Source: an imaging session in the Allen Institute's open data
# Taking turns at the top of visual cortex

At the upper edge of one mouse's primary visual cortex, a change of picture changed which neurons did the work. Drifting stripes drove one set of cells, flashing spots a second, photographs a third and a film a fourth. Each set quietened when its turn ended and came back when its stimulus returned. Of the 78 cells strongly driven by spots, just one was strongly driven by stripes, although both stimuli covered the same part of the visual field. Even the two halves of the film recruited different cells. Yet another set fired hardest after the last stimulus was over, apparently in the dark.

The fibres around these cells told a second story. When the mouse was still and its pupil small, they flashed together in brief bursts, often with a tiny jerk of the eye. Most cell bodies took little part.

## The tissue and the experiment

The outermost layer of the cortex, layer 1, is mostly neuropil, a felt of axons and dendrites. Directly beneath it lie the shallowest pyramidal cells of layer 2/3. These excitatory neurons combine visual input from deeper cells with input from their neighbours and with feedback arriving in layer 1, and they send the result to other cortical areas. They are known to be hard to drive. In anaesthetised mice, about half of the cells at 150 µm responded to drifting stripes, against about 90% in layer 4 (O'Herron et al., 2020, eNeuro).

This session, from the Allen Institute's V1 Deep Dive project, looked shallower still. A two-photon microscope imaged six planes between 50 and 130 µm deep, six times a second for an hour. The mouse, a six-month-old female, made the calcium indicator GCaMP6s in her excitatory neurons. Counting cells seen in several planes only once, 797 neurons were detected; silent ones would have been missed. The top three planes held 6, 23 and 66 of them, and each of the lower three held more than 220, so the volume straddles the border of layers 1 and 2. "Activity" below is inferred from calcium and is not a count of spikes.

The mouse had no task. Head-fixed and free to run, she ran about 7% of the time. She saw drifting stripes (gratings), either filling the screen or confined to a 30° patch. She also saw scattered light and dark spots, photographs, a 30-second film repeated 30 times, and five minutes of plain grey. Each kind of pattern came in two separate blocks.

Spots revealed a receptive field, the place in the visual field that drives a cell, in 186 cells. Dark spots worked best in 62% of them. The fields shifted in an orderly way across the tissue, and about 80% were centred inside the grating patch.

## 1. Each stimulus recruits its own cells

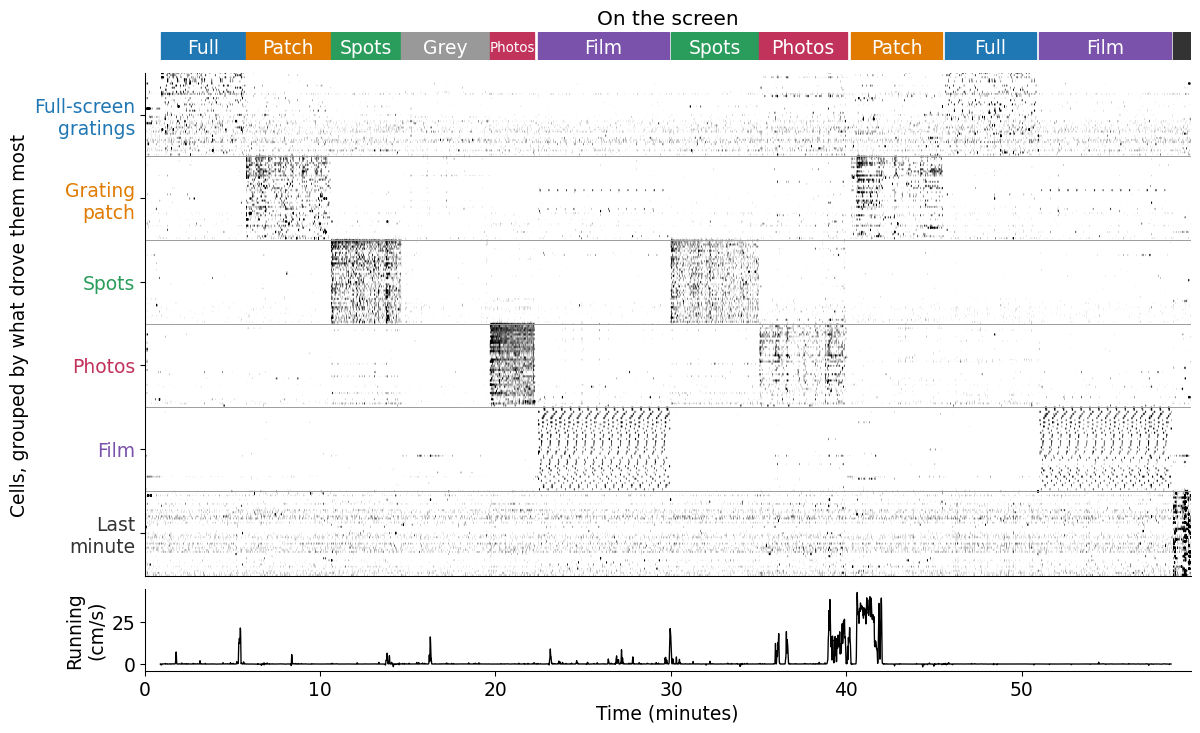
Each row in the figure is a cell, and darker marks mean more activity. The upper five groups contain 40 cells each, chosen from the first block of each stimulus. Their return in the second block is therefore an independent test. The full-screen group was the least exclusive.

Across all 797 cells, those most active in one block were again most active when the stimulus came back 15 to 45 minutes later. The correlation was 0.80 for full-screen gratings, 0.91 for the patch, 0.92 for spots and 0.98 for the film. It was 0.54 for photographs, where a set of 12 gave way to a set of 118. Between the first block of one kind and the second of another it lay between −0.06 and 0.13. These values come from periods when the mouse was still, and the pattern survived complete subtraction of the surrounding neuropil's glow.

The cells also took turns within one kind of stimulus. The two halves of the film correlated at only 0.1, and full-screen gratings at right angles not at all. Patches at right angles shared more cells (0.36), and only the two halves of the photograph set recruited much the same ones (0.82).

Call a cell strongly driven if the stimulus explains more than a quarter of its response variation or, for spots, if it has a pronounced receptive field. Gratings strongly drove 114 cells, spots 78, photographs 88 and the film 85. Only 32 cells belonged to two of these groups, and none to three. Independent membership would give about 53, but undetected silent cells could explain that shortfall. The sharpest split was between spots and gratings, which shared one cell where 11 were expected. Photographs shared cells with both at about the chance rate. The groups were intermingled: a cell's nearest neighbours shared its group no more often than chance.

The division applies to strong responses. Weak ones were widespread, with 93% of cells showing some detectable response to at least one stimulus, though some of that is neuropil glow. Ranking the cells, which gives the weakly active ones equal weight, left modest correlations of 0.07 to 0.39 between kinds of stimulus.

The probable mechanism is a high threshold. Many cells receive some visual drive, but each fires hard only when shape, size and timing all suit it. The groups need not be different cell types, and another film would presumably pick other cells. Still, a cell that looks silent under gratings may be among the most reliable in the circuit under something else.

## 2. Forty-one cells fired hardest when the show was over

About eight seconds after the last film ended, the pupil widened to roughly four times its usual area. The screen had probably gone dark, although no record confirms this. At that moment about two-thirds of the bottom group in the figure came on. The group's activity then ebbed and surged again, with some members joining more than half a minute late. A typical member was clearly active for only a quarter of the remaining minute.

These 41 cells, 5% of the population, were more active in that minute than in any equally long stretch of the stimulus programme. The typical member had fired sporadically before and now reached seven times its earlier average. Other minutes of the session typically held such a record for only a few cells, and at most for 29.

Arousal alone is an unlikely cause, because running, which also widened the pupil, raised these cells' activity by only 18%. Nor were they the ordinary detectors of dark spots: only one had a dark-spot receptive field. The pupil was also wide in the first six seconds of the recording, and the same group was then more active than other cells, although only four members were clearly on.

One guess is that some of these cells signal dimming over a wide area. Another is that a lit screen keeps them inhibited. The later surges may have had other causes. This was one unplanned episode, with no record of running and only a patchy one of the pupil, so it is the least secure finding here.

## 3. A small patch drives the circuit harder than the whole screen

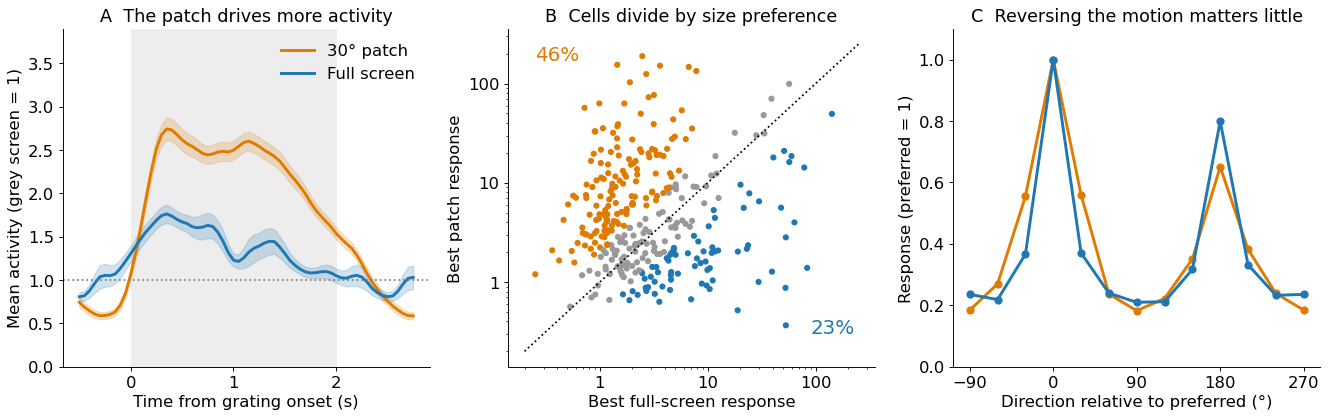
In the still mouse, the grating patch raised mean activity to 2.3 times its level on a grey screen. Full-screen gratings, which contain that patch and much more, raised it only 1.4 times (panel A). The patch won both early in the session, when it came second, and late, when it came first. The neuropil also brightened twice as much for the patch.

Among the 324 cells that responded to either form of grating, 46% gave a best patch response more than twice their best full-screen response (panel B). The 81 cells most strongly driven by the patch typically kept only 16% of their response when their preferred grating filled the screen. But 23% of the 324 went the other way and preferred the full screen more than twofold.

Enlarging the grating thus changed which cells were loudest, yet much of the message survived. Once each cell's change in average activity was allowed for, a readout of stripe orientation learned from patch responses was right on 87% of full-screen trials, where chance is 17%. Of 21 cells strongly driven by both sizes, 18 kept the same preferred orientation.

The loss of response is surround suppression. Other work attributes much of it in this layer to somatostatin interneurons, which pool excitation over a wide area and inhibit pyramidal cells (Adesnik et al., 2012). Those interneurons were not visible here. The cells that preferred the full screen may escape this inhibition, or their receptive fields may simply extend beyond the patch.

## 4. The cells report the tilt of stripes far better than their direction

Turning a full-screen grating 90° away from a cell's preferred orientation cut the typical response to 24%, little above its level on a grey screen. Reversing the motion left 80% of it (panel C above). With the patch, about 20% and 65% remained. Only 16% of the cells responsive to full-screen gratings, and 21% of those responsive to the patch, preferred one direction at least threefold over its opposite. Without the neuropil's glow, these shares rose to about a quarter and 30%.

Pooling cells removed only part of the ambiguity. The whole population identified a full-screen grating's orientation on 97% of trials, but which of 12 directions it moved in on only 57%. Of the direction errors, 88% named the exact opposite. The patch did better, at 70 to 80% correct. With the glow subtracted, direction was read on about 70% of full-screen trials and over 85% of patch trials, so it was far from absent.

This fits the report that orientation selectivity is highest near the surface while direction selectivity grows with depth (O'Herron et al., 2020). A plausible mechanism is that these cells pool inputs that agree about orientation but differ in preferred direction. The gratings drifted at only one cycle per second, however, and faster motion might separate directions better.

## 5. For stripes, ten well-chosen cells match hundreds taken at random

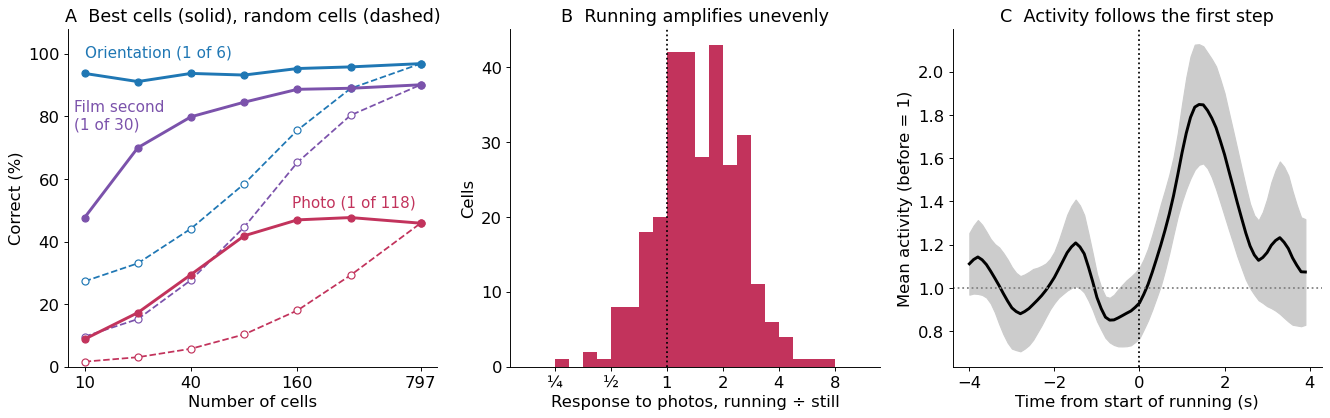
Because strong responses are rare, it matters greatly which cells a downstream neuron listens to (panel A). The ten most informative cells, chosen on some trials and tested on others, identified one of six full-screen orientations 94% of the time. Ten random cells managed 27%, and even 320 random cells reached only 89%.

The film needed more cells. The best 40 identified which of its 30 seconds was playing with 80% accuracy, as did 320 random cells. The whole population reached 90%. This code held across the half hour between the two film blocks. A typical strongly driven film cell was above half its peak for only one second of the 30, and 89% of these cells peaked within half a second of the same moment in both blocks.

Photographs, each shown for about 0.3 seconds, were hardest. All cells together picked the right one of 118 on 46% of presentations, against chance of under 1%. The best 80 cells reached 42%, and 80 random cells reached 10%. These scores owe something to neighbouring pictures, because the photographs came in two fixed orders. A whole-population readout learned on one order scored only 28% on the other.

The likely reason is that each selective cell covers only a few stimuli, so larger sets need more cells. Since the useful cells differ between stimuli, no single small group is likely to serve for all of vision.

## 6. Running amplifies visual responses, unevenly

Running raised the population's response to the same photographs 1.7-fold and to the same grating patches 1.4-fold. The brief, slow runs during the film gave only 1.1-fold. Slow drift is an unlikely explanation, because the gain for photographs appeared both in brief early runs (2.0-fold) and in a later long run (1.6-fold). A wider pupil without running had little effect, between 1.0- and 1.2-fold, but it widened far less than in running, so movement and strong arousal cannot be separated. On a grey screen, running brought no increase (0.8-fold), although only 18 seconds of such running were available.

Individual cells differed widely (panel B above). Of 295 photograph-responsive cells, 44% were significantly enhanced and 2% reduced, the latter no more than chance. The median gain was 1.5, and the middle 80% of cells ranged from 0.8 to 2.8. A cell's gain was moderately repeatable between runs during photographs (correlation about 0.4), but barely carried over to gratings (0.16, not significant). Larger responses made photographs little if any easier to identify: accuracy was about 46% in both states.

Running itself could be read from the cells, but mainly in context. During photographs, the whole population correctly ranked a running moment above a still one 86% of the time, and 40 random cells did so 68% of the time. A readout learned in other parts of the session scored 55%, close to the 50% of guessing.

Mean activity gave no clear warning of movement. Before 15 starts of running, many of them only a few steps, it stayed within chance of baseline. In the two seconds after the start it was 1.5 times baseline (panel C). Likewise, it was unchanged before 100 rapid gaze shifts and rose 35% just after them. A weak early signal, or one in a few cells, could have been missed.

Running therefore seems to scale whichever cells the stimulus has already selected. One proposal from other work is that VIP interneurons inhibit the somatostatin cells and so release pyramidal cells. That account is disputed, because somatostatin cells can also become more active when a mouse runs during visual stimulation (Pakan et al., 2016, eLife).

## 7. In quiet spells the neuropil bursts and the eye jerks

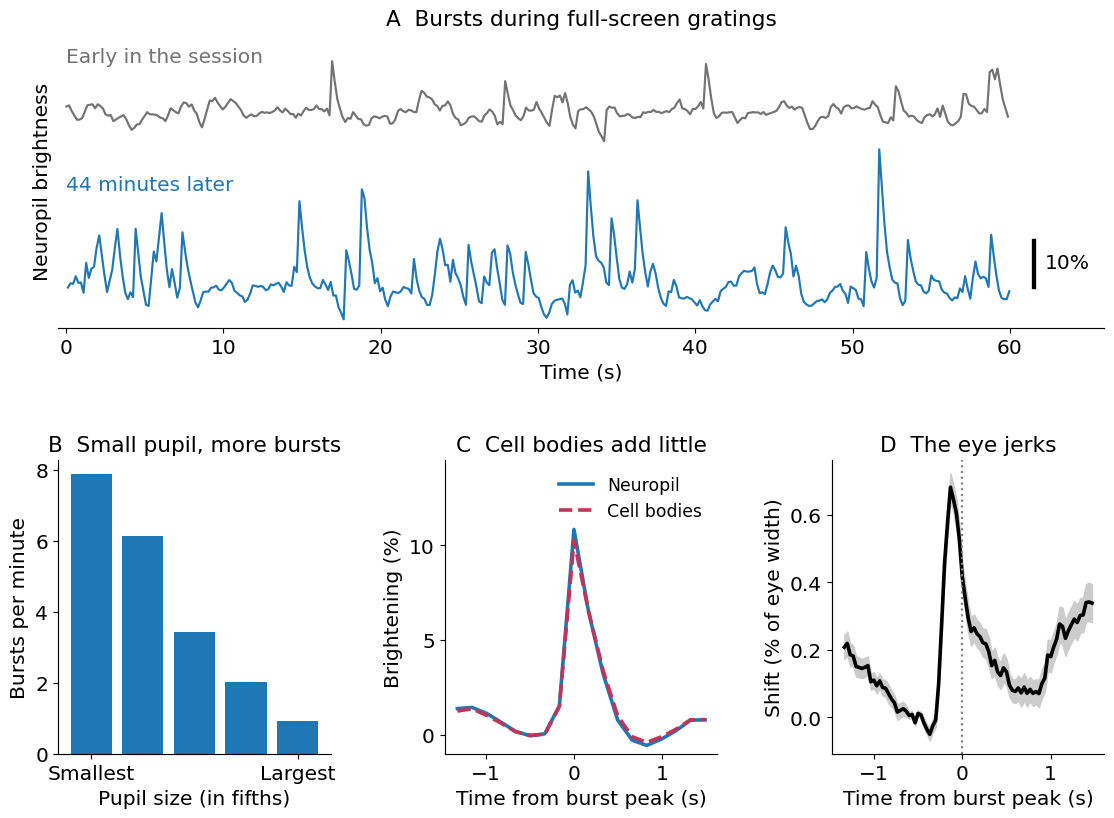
On 243 occasions the neuropil of the whole volume brightened abruptly by at least 8%. These bursts had a median size of 11%, reached 28%, and lasted about 0.4 seconds. They were the large end of a continuous range of fluctuations.

Their rate depended on the animal's state. The first block of full-screen gratings had 1.5 bursts a minute. The second, which began a few minutes after the mouse's longest run, had 14 (panel A). Bursts came nearly eight times a minute when the pupil was smallest and once a minute when it was largest (panel B). The relation held within stimulus blocks in the still mouse, with 120 bursts in the third of the time with the smallest pupil and 34 in the third with the largest. Four minutes of running contained just two.

At first sight nearly every neuron joined in. But the typical cell body brightened only 95% as much as its surroundings (panel C), about what stray light from the neuropil would produce. Only 11% of cells reliably exceeded their surroundings. The visual message also largely survived: in the late grating block, direction was read correctly on 62% of trials with a burst and 57% of those without.

Unexpectedly, the bursts were tied to the eye. In the 0.4 seconds before 53% of burst peaks, the eyeball jerked slightly, compared with 22% of nearby control moments. On average the eye shifted by about 0.7% of its width (panel D), and the lids narrowed. The pupil and the reflection on the cornea moved together, which suggests a displacement of the whole eye, as in a partial blink.

Moving lids change the light entering the eye, but the jerk is probably not just a visual stimulus. It accompanied most bursts even on a blank grey screen, larger jerks did not bring larger bursts, and at most a tenth of all jerks were followed by one. Movement of the brain cannot be excluded. However, all six planes brightened together, with the fast rise and slower decay of a calcium signal.

One guess is that a drowsy brain produces synchronous volleys that reach both the fibres of upper visual cortex and the muscles around the eye, while leaving most local cells below threshold. There is a less benign possibility. Some related indicator-expressing mouse lines have brief epilepsy-like discharges at similar rates, which may appear mainly in neuropil (Steinmetz et al., 2017, eNeuro). Those events formed a distinct class by size and were usually absent from visual cortex, unlike these. Only an electrical recording could settle the matter.

## What this adds up to

In this one mouse, the shallowest pyramidal cells sat in a mesh of fibres that responded broadly and sometimes burst in unison, yet each cell fired strongly for very little. The stimulus chose the cells, and running changed how strongly they answered. Narrow tuning can explain much of the turn-taking. Whether the groups also differ in wiring, and whether the late-firing cells really signal darkness, are questions that a single hour cannot answer.

